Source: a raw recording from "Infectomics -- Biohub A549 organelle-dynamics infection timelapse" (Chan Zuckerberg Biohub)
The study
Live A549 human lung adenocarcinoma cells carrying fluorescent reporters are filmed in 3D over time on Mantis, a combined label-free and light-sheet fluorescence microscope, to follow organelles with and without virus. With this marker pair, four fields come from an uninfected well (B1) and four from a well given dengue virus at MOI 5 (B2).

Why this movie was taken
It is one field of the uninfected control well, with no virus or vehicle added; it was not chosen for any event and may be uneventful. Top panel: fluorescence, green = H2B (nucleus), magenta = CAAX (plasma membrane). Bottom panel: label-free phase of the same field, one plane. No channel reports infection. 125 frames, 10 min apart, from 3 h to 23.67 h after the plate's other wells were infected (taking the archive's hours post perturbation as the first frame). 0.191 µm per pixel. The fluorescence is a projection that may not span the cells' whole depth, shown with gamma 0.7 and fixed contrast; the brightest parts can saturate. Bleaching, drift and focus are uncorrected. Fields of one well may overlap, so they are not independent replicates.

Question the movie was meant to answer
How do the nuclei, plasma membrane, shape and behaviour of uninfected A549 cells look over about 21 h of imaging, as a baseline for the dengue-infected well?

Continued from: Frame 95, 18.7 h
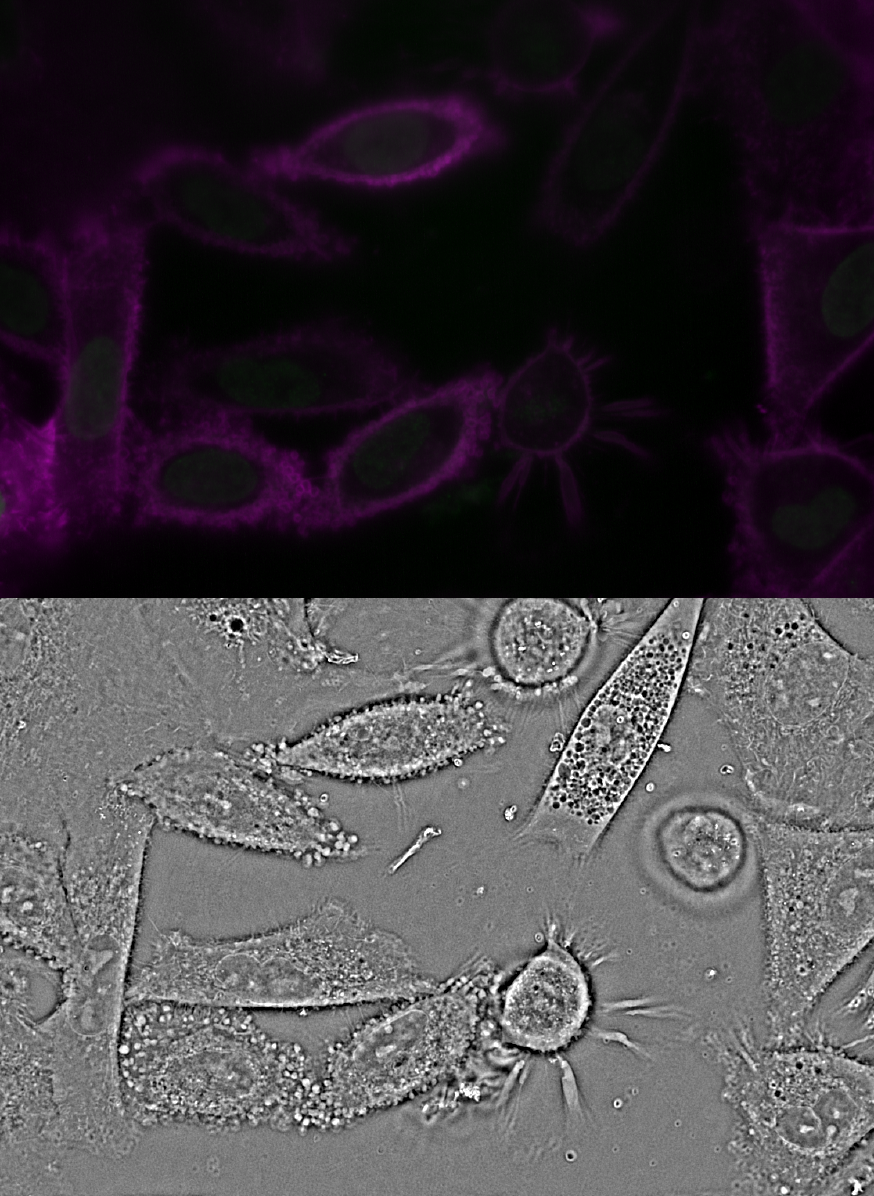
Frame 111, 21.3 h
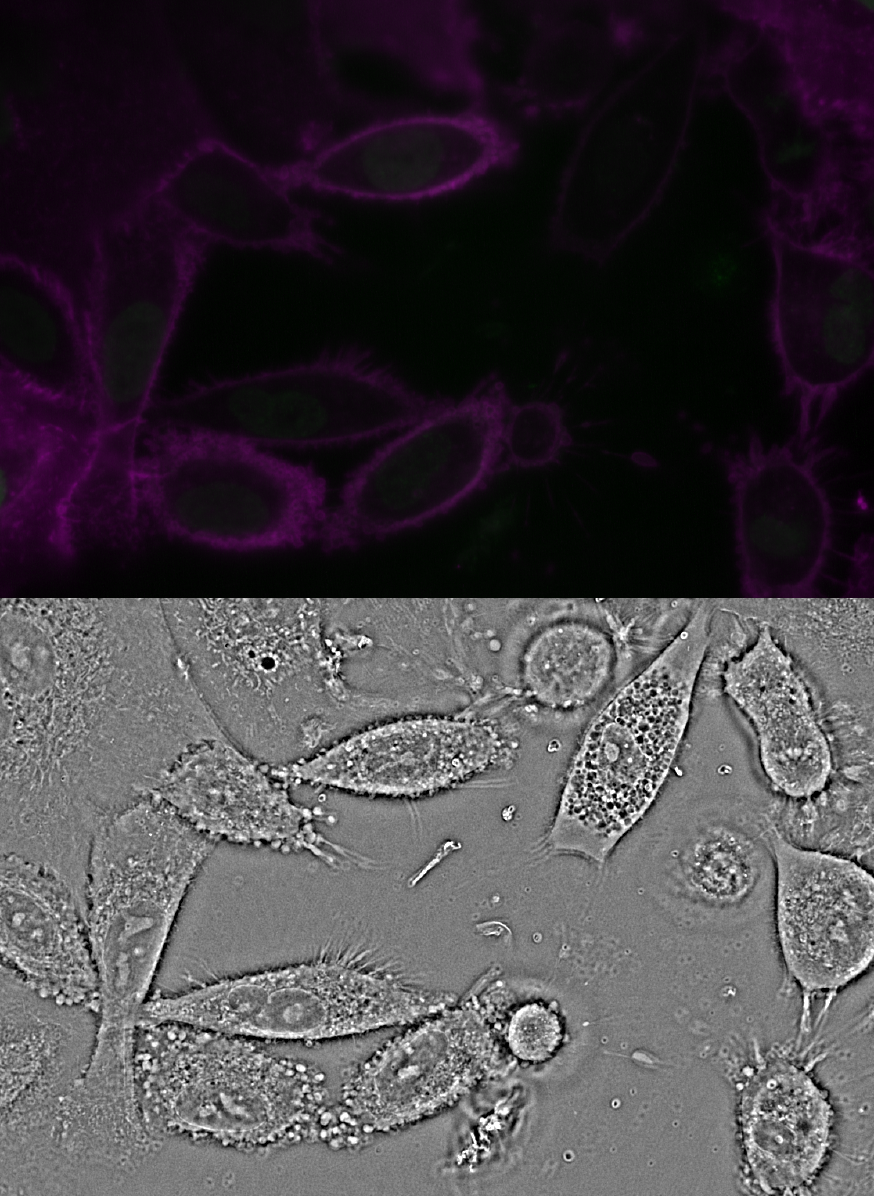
The flat upper cell at the right is dividing. Its nucleus was smooth until 20.5 h; at 20.7 h condensed chromosomes filled its centre, by 20.8 h they had aligned in a metaphase plate across the cell, and at 21.3 h two separated sets mark anaphase. Its sudden contraction was therefore mitotic rounding, with retraction fibres holding its old footprint. About 40 min from condensed chromosomes to anaphase looks close to normal.

Elsewhere cells are dying. The isolated sphere lost its smooth outline between 20.5 and 20.7 h and collapsed into a granular remnant, where a compact, clumped nucleus about 7 µm across showed in H2B and then dispersed. This fits membrane rupture, so that rounding never led to division. The cell right of the pair lost any nucleus-shaped H2B by 19.0 h and shrank from about 14 to 9 µm as its retraction fibres thinned or broke. CAAX still rings it, so it is probably dying with its membrane largely intact. The top sphere's granular chromatin faded without anaphase.

The cell below the dividing one rounded into a teardrop and its nucleus became lobed, probably as spreading tension was lost. The flat cell above the pair withdrew after 20.8 h, exposing a fringe of fibres. The newcomer still migrates, its nucleus about 9 µm farther forward.

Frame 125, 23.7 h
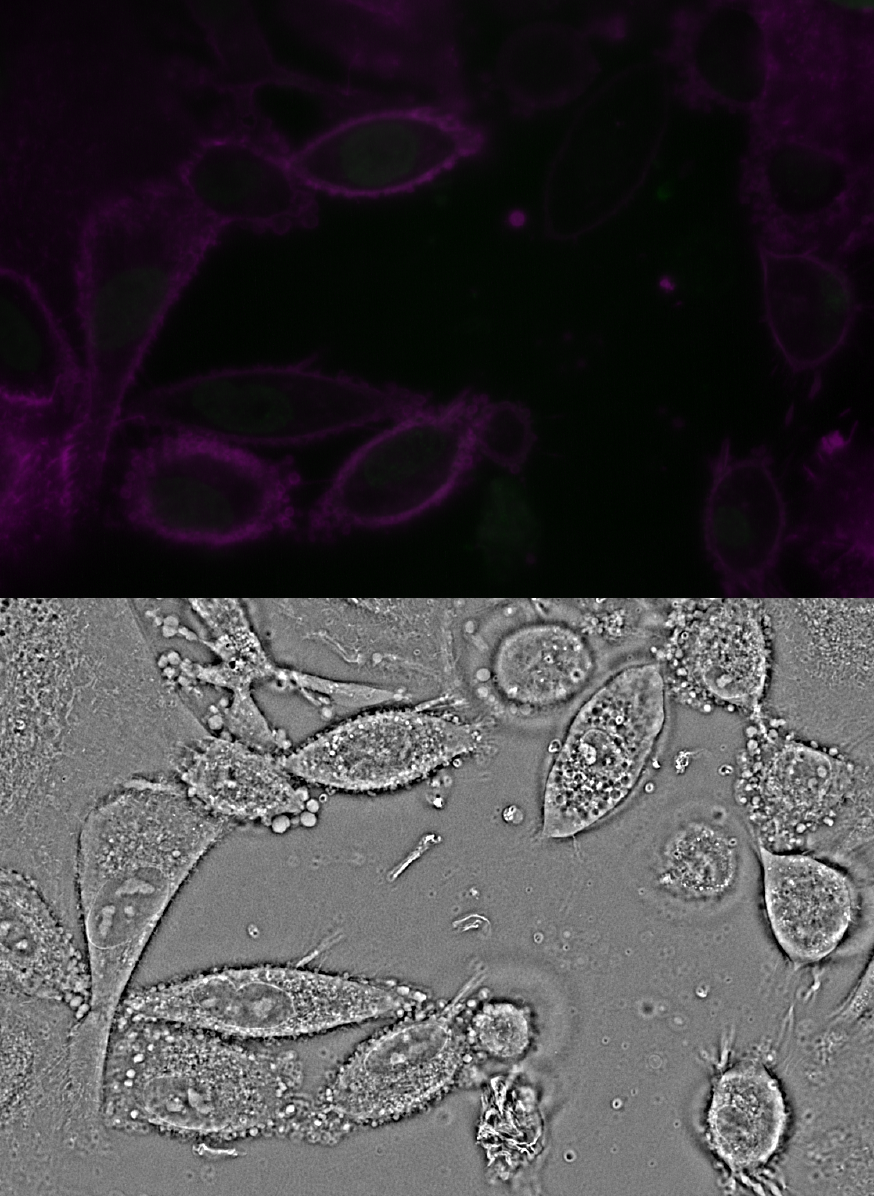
The dividing right-hand cell has completed cleavage. By 21.5 h the furrow had pinched it into two bodies joined by a thin bridge, each holding one compact H2B mass, and by 22.5 h these had broadened into rounded daughter nuclei. The daughters respread fringed with blebs and were still linked by a beaded strand late on. This is the only completed division in the field, so at least one cell kept a working mitotic machinery. The top sphere, by contrast, is still undivided more than 6 h after it condensed its chromatin, which fits mitotic arrest or death after a failed mitosis.

Retraction continues elsewhere. A flat upper-left cell collapsed from about 22.5 h into branched, beaded arms, and the inclusion-filled dim cell released its upper tail by 23.7 h. The teardrop cell narrowed as its lower tethers broke, and its lobed nucleus became more irregular. Free CAAX-labelled spheres are probably resealed membrane fragments.

The newcomer widened its front and its nucleus advanced about 5 µm, becoming broader, which supports the earlier squeezing. Without virus, then, migration and division coexist with rounding, probable mitotic failure and death, so rounding alone cannot indicate dengue damage.

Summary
A549 cells migrate by pushing out actin-driven lamellae, anchoring them, then contracting the rear. They stay spread while adhesion balances actomyosin tension. At 3 h they formed an incomplete sheet of flat interphase cells. One dim cell showed much of this cycle: its front spread until about 4 h while its nucleus followed, about 10 µm in that hour, then its rear withdrew. Ruffles became lamellae, and gaps closed and reopened.

From about 8 h contacts broke and cells drew in, leaving retraction fibres; the dim cell became a spindle and filled with inclusions from about 15.3 h. An isolated cell became a sphere by 16 h and a granular remnant at 20.5–20.7 h, probably by lysis. The cell right of the pair lost its nuclear H2B by 19.0 h, shrank and was probably dying. A top cell condensed its chromatin and rounded at 17.3 h but never divided. A right-hand cell did divide: condensed chromosomes at 20.7 h, metaphase from 20.8 h, anaphase at 21.3 h, cleavage by 21.5 h. A newcomer entered from about 11.2 h and kept migrating. Adhesion loss is clear; its cause is not.

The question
The movie answers partly. Early uninfected cells have smooth oval nuclei, broad lamellae, ruffles and shifting contacts (3.0–5.3 h). Later baseline behaviour includes retraction, rounding, blebbing, inclusions, lobed nuclei and death without virus (13.3–23.7 h), so none of these alone indicates dengue damage. H2B fades severely, already by 5.3 h, but rescaled for display it still separates interphase, mitotic and collapsing chromatin late on, except where nuclei leave the sampled depth. CAAX blurs and dims. The other three fields of this well also retract and round, so the decline is not peculiar to this field, though fields may overlap; one dengue-well field inspected does so too, so infected and control cells need matched counts over time.

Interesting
1. Light dose may drive the retraction. The newcomer entered with far brighter H2B, which fell about threefold between 12.3 and 15.0 h, as expected of a cell arriving less bleached from outside the illuminated area; it stayed spread while central cells rounded. High light doses cause rounding, arrest and death in another cell line (PMC12738901). Moderate confidence: flat cells at the left also persisted, and medium or density could matter. Compare never-illuminated positions and graded exposures, with a death dye.

2. Mitosis looks scarce and uneven. A549 populations commonly double in roughly a day, yet about a dozen nuclei gave one completed division and one probable mitotic entry that stalled for over 6 h. Light-induced arrest is possible. Low to moderate confidence, because the sample is small and cells cross the field edge. Test with a FUCCI reporter, EdU and γH2AX staining in imaged and unimaged cells.

3. The dim cell, after migrating and becoming a spindle, filled with rounded inclusions that enlarged until about 20 h, and it remained attached at 23.7 h. They look dark in phase, whereas lipid droplets have a high refractive index (PMC6027917), so dilute vacuoles such as swollen endolysosomes are favoured, though focus can invert contrast. Stain with LysoTracker, a LAMP1 marker and BODIPY.

